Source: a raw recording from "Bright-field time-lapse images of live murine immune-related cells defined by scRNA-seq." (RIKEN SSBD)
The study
The depositors filmed single live mouse cells in bright field, then isolated each with an automated cell picker and profiled it by single-cell RNA sequencing, which gave its type. One set covers three cell lines (T cell, leukemia, hematopoietic progenitor); the other covers primary blood CD4+ T, CD8+ T and B cells.

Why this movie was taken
It is one of many recordings pairing a cell's appearance over time with a sequencing-defined type. This cell was typed as leukemia line; the three lines were apparently imaged as a mixture (inferred from the file name). Greyscale transmitted light, one focal plane, Nikon Ti2-E inverted microscope, 20x objective. Brightness is optical contrast and depends on focus; there is no reporter. 30 frames, 1 min apart, 0 to 29 min. Single panel, 32 x 32 µm, enlarged 4x from 100 x 100 px (0.08 µm per pixel as shown), fixed contrast, no frames dropped or averaged. The crop seems re-centred on the cell, so travel cannot be read and surroundings may shift. Any other cell in view is of unknown type. No treatment is recorded; medium, temperature and substrate are unknown.

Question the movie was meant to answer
What do the shape, texture and movements of a cell of this type look like over about half an hour, and do they change?

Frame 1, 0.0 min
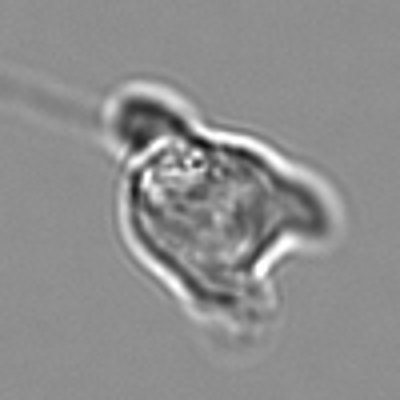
This is a single mouse leukemia-line cell, later identified by its RNA. It has no reporter, so contrast comes from refractive differences and focus. In blood-derived cells generally, a thin actin-myosin cortex under the plasma membrane sets shape: actin polymerization pushes out lamellae or pseudopods, while myosin tension, working against internal pressure, drives blebs and retraction. A large nucleus usually fills much of the body, with organelles crowded into the remaining cytoplasm. The recording asks how far this machinery reshapes an untreated cell in half an hour, for comparison with its sequencing-defined type.

The cell starts out irregular rather than resting as a sphere. Its body is about 13 µm across and carries smooth, organelle-poor lobes at two separate sites, plus a fainter, ruffled fringe at a third that is probably a thin lamella or a cluster of small blebs. Refractile granules, perhaps vesicles or lipid droplets, gather beneath one lobe; the mottled centre probably includes the nucleus, though no nuclear border is certain. A blurred strand leads away from that same lobe and could be a trailing process out of focus, or foreign material. The continuous, sharp margin suggests an intact cell, but one frame cannot show which protrusions are growing or retracting.

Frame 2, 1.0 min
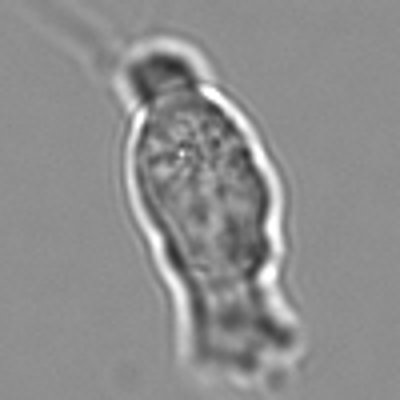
The cell has polarised along one axis within a minute and begun to crawl toward its ruffled fringe. The fringe has become a broad extension about as solid as the cell body, with an uneven, lobed tip, and the smooth side lobe is gone, either retracted or swept into this extension. Measured against faint, fixed texture in the background, the tip has advanced about 11 µm and the cell's centre about 9 µm, while the opposite lobe followed by only about 5 µm. The cell therefore stretched to roughly 27 µm end to end and its body narrowed. Probably actin-driven protrusion won at the fringe while cortical myosin squeezed the flanks and pushed cytoplasm forward; rolling in weak adhesion alone would not carry both ends the same way.

The opposite lobe persists as a cap behind a slight neck, with the blurred strand still leading from it, away from the direction of travel. Because the strand has kept to that lobe as the cell moved, a trailing tether or process looks more likely than loose material. The lobe is therefore probably a uropod-like rear, and the fringe the front. The granules stay in the rear half but are more dispersed and less refractile, partly perhaps from a focus shift.

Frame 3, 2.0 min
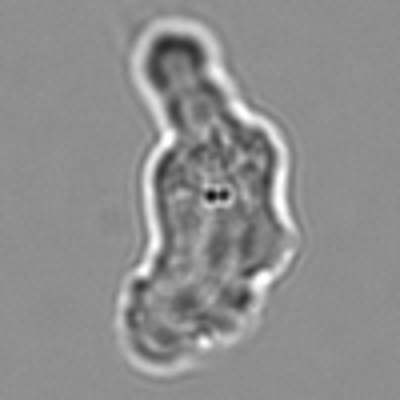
The cell is crawling on as a unit, front lobe first, and drawing its rear out into a tail. In one minute front, centre and rear cap have all moved about 11 µm the same way, and overall length has barely changed. The cap behind the neck now forms a smooth, blunt finger roughly 8 µm long, about twice its earlier length, but its tip moved forward with the cell. It is thus not pushing out backwards: the body behind it has narrowed into a longer neck as cytoplasm moved ahead. The leading end has remodelled from a ragged tip into a broad, rounded lobe bent toward one side, and a small angular bulge has appeared on the other flank. Actin-driven protrusion in front and cortical contraction behind would together explain this.

The finger still fits a uropod-like rear, since it trails the movement. The strand beside it has shrunk to a faint stub, so part of it has probably retracted, detached or left focus.

Granular cytoplasm now reaches the finger's base. Two compact granules sit mid-body, probably vesicles or lipid droplets; their dark contrast may reflect focus rather than new formation.

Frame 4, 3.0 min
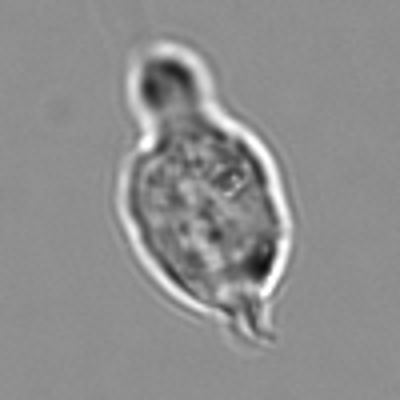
The cell has caught up with itself: its rear moved forward faster than its front, and the cytoplasm gathered into a compact oval body. In one minute the knob end advanced about 11 µm but the leading tip only about 6 µm, so the cell shortened from about 28 to 24 µm while its body widened from about 11 to 13 µm. Much of the broad front lobe was therefore overrun by the arriving body rather than withdrawn, although the side that had bent outward did pull in, and the flank bulge was absorbed. Myosin-driven contraction of the rear probably did this; in neutrophils, tail retraction depends on RhoA and myosin [PMC3808352].

At the leading end only a small tuft of thin, ragged projections remains, perhaps short spikes or membrane folded as the lobe was consumed. The opposite finger persists as a shorter, smooth, organelle-poor knob on a neck. Because that knob still trails the movement, it remains the rear and the ragged end the front.

The granule pair is no longer distinct; a refractile cluster near one flank could be the same granules displaced or refocused.

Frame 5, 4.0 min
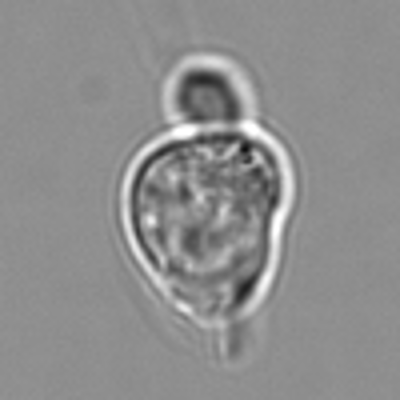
The cell has slowed and is closing off its smooth knob from the body. It advanced only about 2 to 3 µm in this minute, against roughly 10 µm in each of the minutes before. At 3 min a broad neck joined knob and body, with cytoplasm running through; now the neck is gone, the body has squared into rounded shoulders, and its refractile margin continues across the knob's base. Probably cortical actin and myosin tightened or reassembled there, draining some cytoplasm back, since the knob is shorter. The knob tilting out of the body's plane could give the same line, so pinching off is not shown.

Granules now crowd beneath that boundary, including a compact dark pair that may be the earlier flank cluster moved closer to the knob, as if organelles are excluded from the knob. In migrating dendritic cells lysosomes gather toward the uropod [PMC8184920], which would fit, but nothing identifies these granules.

The leading end tapers, and its ragged tuft has condensed into a thin, blurred stalk; very faint streaks along one side of it may be a very thin sheet. A shallow new indentation on one flank suggests local contraction. Faint lines trail beyond the knob again, so I dismissed the tether too firmly.

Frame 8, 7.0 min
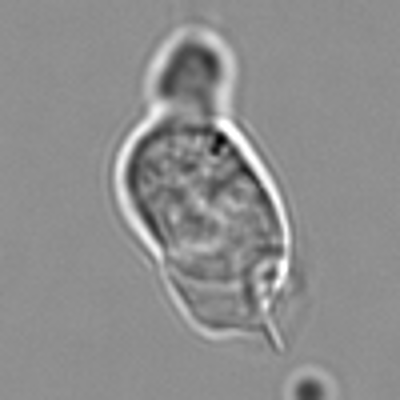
The cell is crawling again and has rebuilt its leading end into a thin, spreading lamella, probably by actin polymerization. The stalk first became a bundle of tapering spikes at 5 min. By 6 min that end had filled into a smooth cone with a fold-like line along its axis, and now a clear sheet reaches about 5 µm beyond the granular cytoplasm. The sheet's weak contrast suggests it is thin and organelle-poor, as in actin-rich lamellae of other cells. A straight spike about 4 µm long stands at one corner, either a filopodium-like bundle, a retraction fibre or the sheet's edge folded over.

Through all three shapes the cell kept moving toward this end, about 21 µm in three minutes. Spikes, cone and sheet were thus successive forms of one advancing front.

The opposite knob followed at nearly the same speed, then lengthened to about 7 µm, and cytoplasm again seems continuous through its neck. The apparent closure at 4 min was therefore reversible, or partly tilt. Dark granules stay beneath its base. Migrating leukocytes typically carry an actin-rich lamellipodium in front and a uropod behind [PMC2808253]; this cell's layout and direction of travel fit that pattern.

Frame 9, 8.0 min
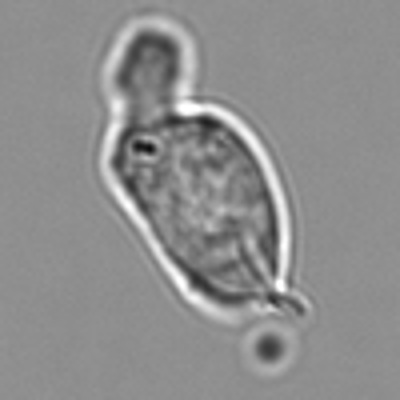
The cell has filled or folded up its thin lamella, and granular cytoplasm now reaches almost to that end. Its body and knob each moved forward about 4 µm while the broad edge of the sheet gained only 1 to 2 µm, so the body has flowed into the space the sheet opened, probably with cortical contraction behind pushing it. A fold-like ridge runs to the corner where the straight spike stood, and only a short, curved process remains there, perhaps the bent spike or folded lamella.

An out-of-focus particle ahead of this end is now almost touched by it. The particle has stayed within about 0.5 µm of its place against the background texture, so the cell is approaching it, lamella first, rather than the particle drifting in.

The knob persists with an open neck but sits to one side, and the dark granule pair has crossed beneath its base. Rolling about the long axis could move both together; cytoplasmic flow or motor transport could also carry the granules.

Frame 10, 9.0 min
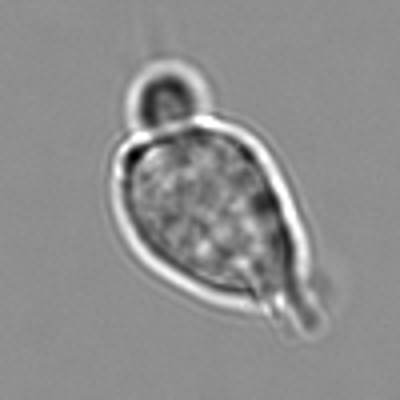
The cell has lunged forward and pulled in its rear knob. Its centre advanced nearly 10 µm in a minute and the knob's tip about 11 to 12 µm, so the rear gained on the body: the knob has shortened from about 7 to 4.5 µm, and a refractile line again crosses its base. As at 4 min, cortical contraction there probably pushed cytoplasm into the body, which is now about 1 µm wider. Tilt could also draw that line, so the knob need not be sealed off. Faint parallel lines reappear beyond the shortened knob, pointing back along the path, which strengthens the case for a trailing process at a uropod-like rear.

At the front, the short curved process has become a straight, blunt finger about 4 to 5 µm long, continuous with one flank, beside small ragged projections. Renewed protrusion or lamella rolled into a tube could explain it.

The cell has moved over the place where the particle lay. The faint blur beside the finger is several µm from there, so it may be out-of-focus membrane rather than the particle. The granule pair is unresolved; a dark wedge at the nearby shoulder may contain it.

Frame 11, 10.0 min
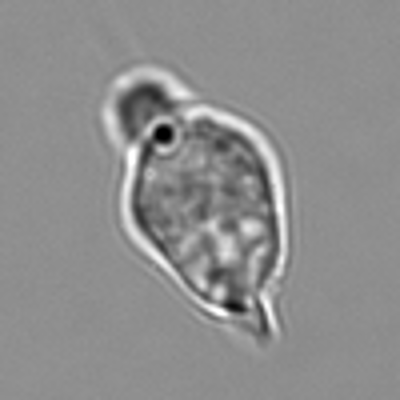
The cell has turned and surged toward the side of its finger, while reopening the junction between knob and body. It covered about 11 µm in this minute, roughly 30° off its former long axis, and the knob followed the same way. The refractile line across the knob's base has broken up, leaving only an arc around a round, dark granule about 2 µm wide. As at 7 min, the boundary was therefore temporary cortical tightening or tilt rather than pinching off. The knob now leans over the shoulder that held the dark wedge, so the granule is probably that wedge brought into focus. A lipid droplet or dense vesicle would fit, but a particle on the cell surface is possible.

The faint strands beyond the knob have swung round with it and point back along the new direction of travel, good evidence that they are attached and trailing, though retraction fibres remain an inference.

At the front, the blunt finger has shrunk to a tapered, web-like point about 3 µm long, probably because the body advanced into it or it folded. Bright, vesicle-like structures now stand out in the adjoining third of the body, while finer mottling, perhaps nucleus, fills the rest. Slight rolling or refocusing could explain both the granule and this apparent sorting.

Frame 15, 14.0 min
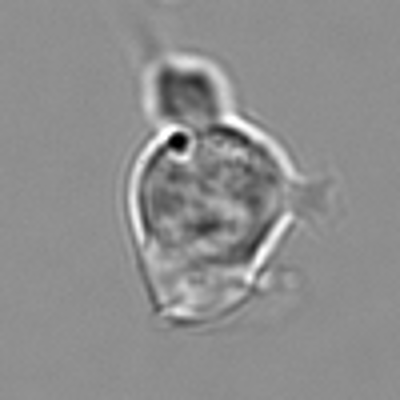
The cell has repeated its earlier protrusive cycle and opened a larger lamella at the same end, but its advance has slowed as the sheet spread. The web-like point became a forked spike by 11 min, then a cone with a fold-like line running into the body at 12 min. By 13 min it had spread abruptly into a broad, thin, ruffled sheet, as it did from spikes to cone to lamella at 5 to 7 min. Actin polymerization probably drives the spreading, though the repeated fold suggests that my 8 to 10 min "fingers" were partly a folded or edge-on sheet that rolling turns into view. The cell moved about 11 µm in these four minutes, front first, and only about 1 µm in the last.

Granular material now enters the sheet behind a smooth, arched edge, while a compact, mottled body, probably containing the nucleus, stays behind. A second thin fan stands on one flank; the taut edge between them suggests tension, perhaps between adhesions.

The knob, its strands and the dark granule persist at the rear, supporting stable polarity. A particle touching the knob at 11 min then stayed put while the cell moved away from it. It may be the particle the cell met at 8 min, shifted about 6 µm as the cell passed over.

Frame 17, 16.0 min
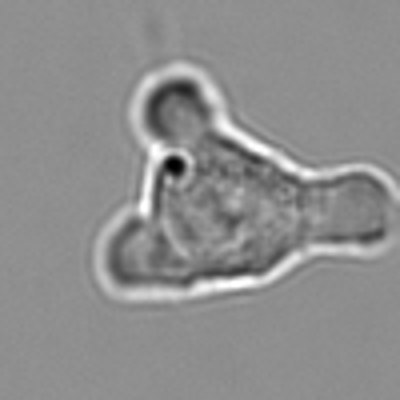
The cell has split its front into two competing protrusions. By 15 min the single arched sheet had given way to thin, ragged sheets at two corners, separated by a notch in the refractile margin; the larger grew beside the earlier flank fan, which it probably absorbed. By 16 min both corners are thick, smooth lobes at nearly opposite sides, one about 5 µm long and the other at least 7 µm, running out of the crop. Contraction between them probably drove cytoplasm into the actin-built sheets, as at 8 min, though bleb-like swelling or sheets lifting off the substrate would also look like this.

The knob persists and has rounded, with the dark granule still at its base, so my "stable polarity" holds for that end only: the front is being renegotiated. The strands have faded to a detached-looking smudge, perhaps released or out of focus. Fine granules stop near the longer lobe's base, and a curved line now bounds part of the mottled centre, possibly the nuclear edge.

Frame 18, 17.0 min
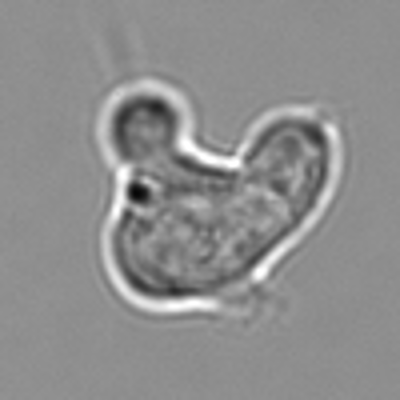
The cell is resolving its split front, and has almost stopped while it does so: its centre moved only about 1 µm in this minute. The body has swallowed the shorter lobe: mottled cytoplasm now fills that corner to a smooth, round margin, and the gap that separated the curved line from the lobe's edge has largely closed. The lobe's outer edge also came in by roughly 2 to 3 µm, so probably the nucleus and cytoplasm moved into it as its neck widened while the lobe itself partly retracted.

The longer lobe has shortened and bent toward the knob, leaving a taut concave edge between them. Coarse, vesicle-like structures now occupy this formerly clear lobe, suggesting that organelles have flowed in, although tilt or focus could also reveal them.

A faint ragged fringe, about 4 to 5 µm wide, has broken the refractile margin between the two lobes, roughly opposite the knob. It is probably new actin-driven ruffling, and could become a replacement front.

The knob keeps its dark granule, and parallel strands reappear beyond it, so my suggestion that they had been released was probably wrong; they had more likely left focus.

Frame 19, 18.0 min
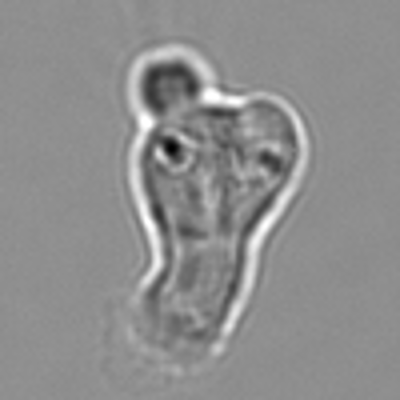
[18.0 min] The cell has settled its contest between fronts: the faint fringe opposite the knob has probably become the new leading end. Within a minute a column about 6 to 7 µm wide and 10 to 12 µm long has formed there, ending in a thin, ragged sheet that lacks the strong refractile margin of the flanks. Actin-driven spreading at that tip, with cortical tension squeezing the flanks and pushing cytoplasm forward, would explain this. Both competing lobes have lost out: the bent one is now only a rounded shoulder beside the knob, and the rounded corner has flattened into the opposite flank. The cell again has one long axis, about 26 µm.

The knob and its dark granule persist, so the rear appears to have outlasted this change of front. The granule now sits inside a refractile, oval outline and farther from the margin, favouring an inclusion in a vacuole over a surface particle, though rolling could mimic this. A second dark body shows in the shoulder. The curved, possibly nuclear line is no longer traceable.

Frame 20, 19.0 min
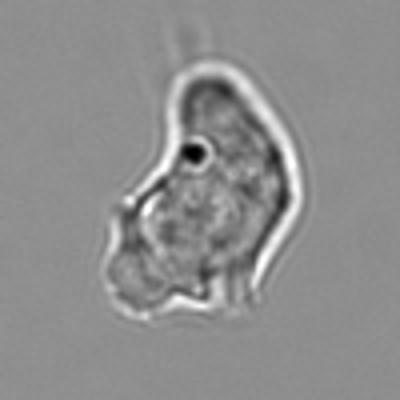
The cell has merged its rear knob into the body and shortened along its axis, from about 26 to 21 µm, mainly by bringing its rear forward. The rear tip advanced about 3.5 µm while the solid leading margin roughly held its ground and the thin sheet beyond it was lost. The neck has opened so widely that knob and shoulder now form one smooth, tapering rear. Relaxation of the cortical constriction at the neck, with contraction along the cell, would let cytoplasm equalise like this, though rolling could also hide a neck. The faint strands still trail from this tip and the dark granule lies about 7 µm from it, so it is probably the same rear.

The body has moved down into the front column, widening it to an uneven margin with a lobe at one corner and a ragged, ridged fringe at the other. The leading end is thus still the one that formed at 18 min, now broader. Behind the lobe, a curved line partly bounds a mottled region about 8 µm across, probably the nucleus moved forward.

The granule's outline is now a near-perfect ring, which focus alone could produce, weakening my vacuole interpretation.

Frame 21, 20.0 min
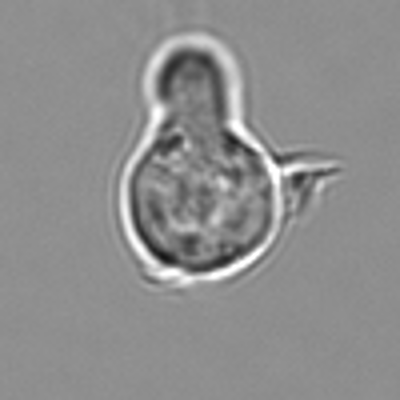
The cell has surged forward over its own front and rounded up, and its rear knob has re-formed. Against the background the body advanced nearly 7 µm and the rear about 8 µm, and the leading margin gained about 6 µm. The ragged lobe and fringe were therefore mostly overrun or absorbed rather than pulled back. What remains is a smooth body about 13 µm across with a largely continuous refractile margin and only a small fold at the leading edge. Cortical contraction probably squeezed cytoplasm forward and gathered it. Renewed narrowing at the neck would restore the knob, now about 7 µm long, although rolling could bring it into profile. The merger at 19 min was therefore temporary or only apparent, and faint strands still lie beyond the knob.

A thin fan about 5 µm long, edged by a straight spike, now projects from the flank near the knob. It stands within 2 to 3 µm of where the ragged fringe of 19 min stood, so it is probably a remnant of that fringe left in place as the body passed, although a new actin-rich sheet is possible.

An irregular dark patch at the neck is probably the former granule, tilted or out of focus; the loss of its ring further weakens my vacuole reading.

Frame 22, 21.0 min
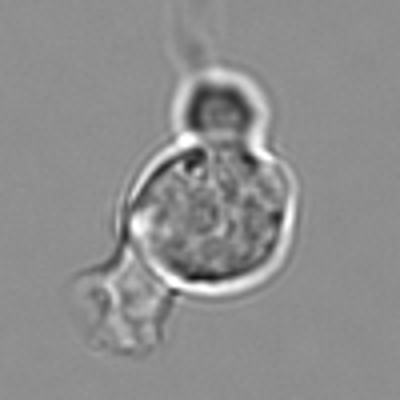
The cell has opened a new lamella and is already steering toward it. A thin, ruffled sheet about 7 to 8 µm across now spreads from near the small fold at the leading edge, and the body has moved about 4.5 µm, veering roughly 40° toward the side on which the sheet stands. The fold was probably a collapsed sheet that actin polymerization re-expanded. The body's refractile margin still runs largely unbroken behind the sheet, unlike at 14 min, when granular material had entered it, so few organelles have yet followed.

The flank fan has gone, retracted or out of focus. Rolling could have carried it round to become this sheet, but the knob and dark granule kept their places relative to each other, which makes a large roll less likely.

At the rear, the knob has shortened from about 7 to 5 µm and a pale band crosses its base, consistent with another temporary tightening or tilt. The strands beyond it are clearer and meet its tip, supporting attachment. The granule is compact again beside the neck, so its patchiness at 20 min was probably focus or tilt.

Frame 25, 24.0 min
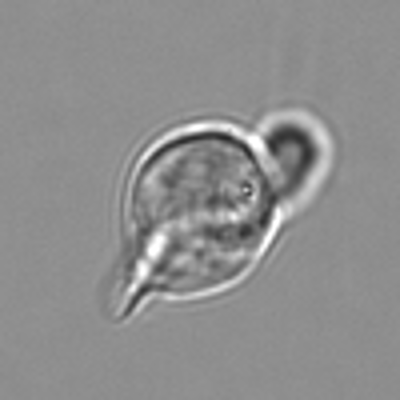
The cell followed its lamella once more, then stopped and began to pivot about its rear. By 22 min it had moved about 6 µm toward the sheet: the rounded-body lamella was gone because the body now covered much of its ground, a forked tuft stood nearby, and a ruffled margin opened farther along the flank. At 23 min the advance reversed. A faint, arched sheet about 13 µm wide bordered that flank, but the body drew back about 4 µm. Now the sheet has given way to a tapered spike about 4 to 5 µm long. A bright ridge runs from the spike deep into the body, so the sheet has probably folded or turned edge-on, although rapid actin turnover with retraction is possible.

The ridge separates a smoother domain, perhaps containing the nucleus, from granular cytoplasm.

The knob persists, again with a refractile line across its base, but lies about 55° farther round the body than at 21 min. From 22 to 24 min the knob ended within about 1 µm of where it began, so it is mainly the body that has swung around a parked rear. The fading strands keep their direction and place, as expected if the rear is tethered there. Loss of one dominant front, an anchored rear or both could have ended the run. The granule now lies on the knob's axis, which fits some rolling.

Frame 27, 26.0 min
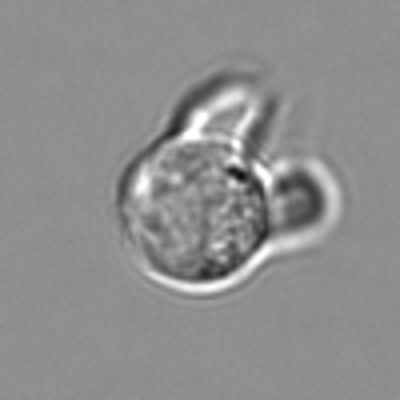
The cell has abandoned one front and opened another on its side, while its body keeps swinging around the parked knob. By 25 min the body had drawn back about 5 µm from the ground under the spike. In the same minute it bulged about 4 µm away from the knob, stretching to about 15 µm with a broad end bordered by a faint fringe. Mottled cytoplasm filled that end, so cytoplasm briefly followed the fringe rather than the spike. Within another minute the body rounded back to about 12 to 13 µm, probably by cortical contraction, and a clear lobe or upturned sheet about 6 µm long rose from previously smooth flank, roughly 80 to 90° from the knob and facing back toward ground already crossed. The body margin still crosses its base, so few organelles have entered. Local actin polymerization is likely, though rolling could expose an existing sheet.

The knob keeps its size and has shifted only about 2 µm since 24 min, yet the body has turned another 25° or so about it. The strands have kept their direction and place within about 1 µm and now pass beside the knob's tip. This fits a body pivoting around an anchored rear. The granule regained its ring, then became a dark bar nearer the new protrusion; focus or rolling could explain both. Coarse granules crowd beside the knob, while a smoother region, perhaps nucleus, lies opposite.

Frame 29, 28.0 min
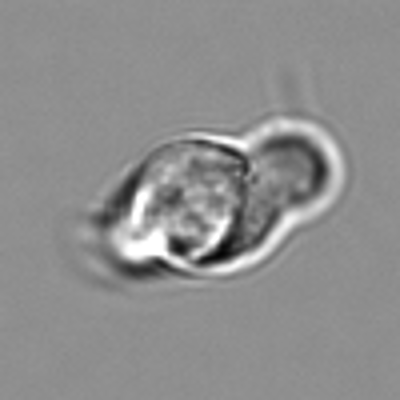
The cell has dropped its side lobe and pushed out opposite the knob, restoring one long axis without yet travelling along it. By 27 min the lobe was smaller and lay beside the knob, while a strongly refractile patch about 4 µm wide appeared within the body's outline on the far side. By 28 min refractile material forms a blurred projection at that end. The patch was therefore probably a protrusion pointing out of the focal plane that then tipped or rolled to the edge, though a vacuole could also refract strongly.

The knob has thickened and its neck widened, with granular cytoplasm now filling its base, so cortical constriction there has probably relaxed again. A sharp curved boundary separates this cytoplasm from a mottled domain about 9 to 10 µm across. That domain is perhaps the nucleus, but a membrane fold could draw the same line.

The knob has stayed within about 1 to 2 µm of its place while its bearing from the body swung back about 15 to 20°, and the strands again meet its outer edge, so it still looks attached to them, although overlap remains possible. The body's centre has moved only about 2 µm per minute.

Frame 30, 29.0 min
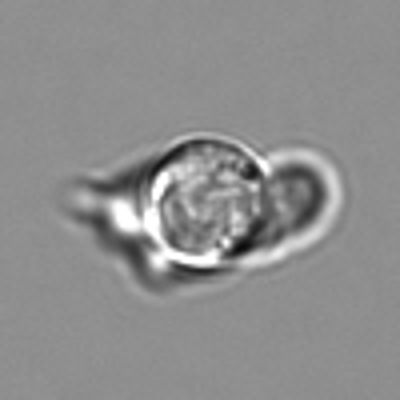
The cell has spread its blurred projection into a broad, two-cornered front while its body rounds up behind it. One corner tapers about 7 µm from the body and the other bulges along the flank, with a concave edge between them. Actin-driven spreading is likely, perhaps partly above or below the focal plane. A refractile margin separates front from body, so few organelles have probably followed, and the rear has not moved: the knob is still within about 1 µm of its place a minute ago.

The mottled domain is now a nearly circular body about 10 µm across, with the probable dark granule, about 2 µm wide, and bright vesicles inside its rim. The 28 min boundary therefore more likely outlined the compact cell body, nucleus included, than the nucleus alone. Cortical tension could round it, though tilt would also sharpen this outline.

The knob has come into line opposite the front as the body turned about 15 to 20°, and the strands have vanished, detached or out of focus. Over the half hour the cell crawled about 105 µm front-first until 22 min, replacing its front repeatedly while keeping one trailing, uropod-like knob. It then stalled, drew back roughly 10 µm and pivoted about that knob. Whether this last front will restart the run is not shown.

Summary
This leukemia-line cell is a migrating, polarised cell: protrusions repeatedly form at one end, and a smooth, organelle-poor knob trails at the other. Although the crop follows the cell, faint fixed texture and specks in the background reveal its travel. It crawled about 105 µm front-first in 22 min, then stopped and pivoted about its rear. Actin polymerization probably builds the thin sheets, and cortical actomyosin probably pulls in the rear and narrows the knob's neck, but neither was labelled.

The cell began irregular (0 min) and elongated to about 27 µm by 1 min. By 3 min its rear had caught up, gathering it into an oval. It averaged about 7 µm per minute to 13 min, with steps near 11 µm, through spikes, cones and lamellae; each front was largely overrun by the advancing body. Advance nearly stopped as the front split into two lobes (16 to 17 min), then resumed when a new front formed opposite the knob (18 min). The body surged forward and rounded at 20 min and followed a last lamella to 22 min.

From 23 min the knob stayed within about 3 µm while the body swung around it and drew back about 10 µm, with short-lived fronts in several directions. A two-cornered front stood opposite the knob at 29 min. Rolling and focus changes could explain some of the shape transitions.

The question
The movie answers this clearly for this one cell's outline and travel, partly for its texture, and not for the cell type as a whole. Shape changes nearly every minute: irregular at 0 min, knobbed with a lamella at 7 min, three-lobed at 16 min, a rounded body with knob at 20 min, and compact between front and knob at 29 min. Behaviour changes too, from a persistent run to a pivoting stall. Stage drift is an unlikely source of the travel, because it follows the cell's own axis through its turns. The interior stays mottled and granular, with clear protrusions and, from 10 min, a conspicuous dark granule, but focus and tilt limit what texture means. Other leukemia-typed recordings of the set range from a round cell that hardly moves (about 0.4 µm per minute) to crawling cells with lamellae. Nothing shown here is therefore a signature of leukemia.

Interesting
1. The knob trails the run and outlasts many fronts, while a line across its base comes and goes (4, 9, 21 and 24 min). It is probably a uropod, the rear structure of migrating leukocytes [PMC2808253], with a contractile neck; its place at the rear is well supported, its molecular identity is not. Granules gather near it, as lysosomes do near the uropod of dendritic cells [PMC8184920]. Image labelled myosin, ezrin-family proteins, lysosomes and membrane in 3D, and inhibit myosin or ROCK.

2. The same end twice passed from spikes through a folded cone to a lamella (5 to 7 and 11 to 13 min), and the cell hardly advanced as the second, larger sheet finished spreading (14 min). This could reflect recurrent actin assembly, or one sheet repeatedly folding and unfolding. Two rounds do not establish a rhythm, so confidence is low to moderate. Image an actin reporter volumetrically every few seconds, with and without Arp2/3 inhibition.

3. A faint strand accompanied the knob along most of the path, then kept its place within about 1 to 2 µm as the body pivoted (22 to 28 min). Its two bright edges keep a constant spacing of about 3 µm, so it may be one out-of-focus fibre. Attachment to the knob is likely; whether it anchors the cell and ended the run is a guess. Migrating cells do leave retraction fibres in their wake [PMC9786993]. A membrane dye, surface-reflection imaging and gentle flow or cutting of the strand could test this.

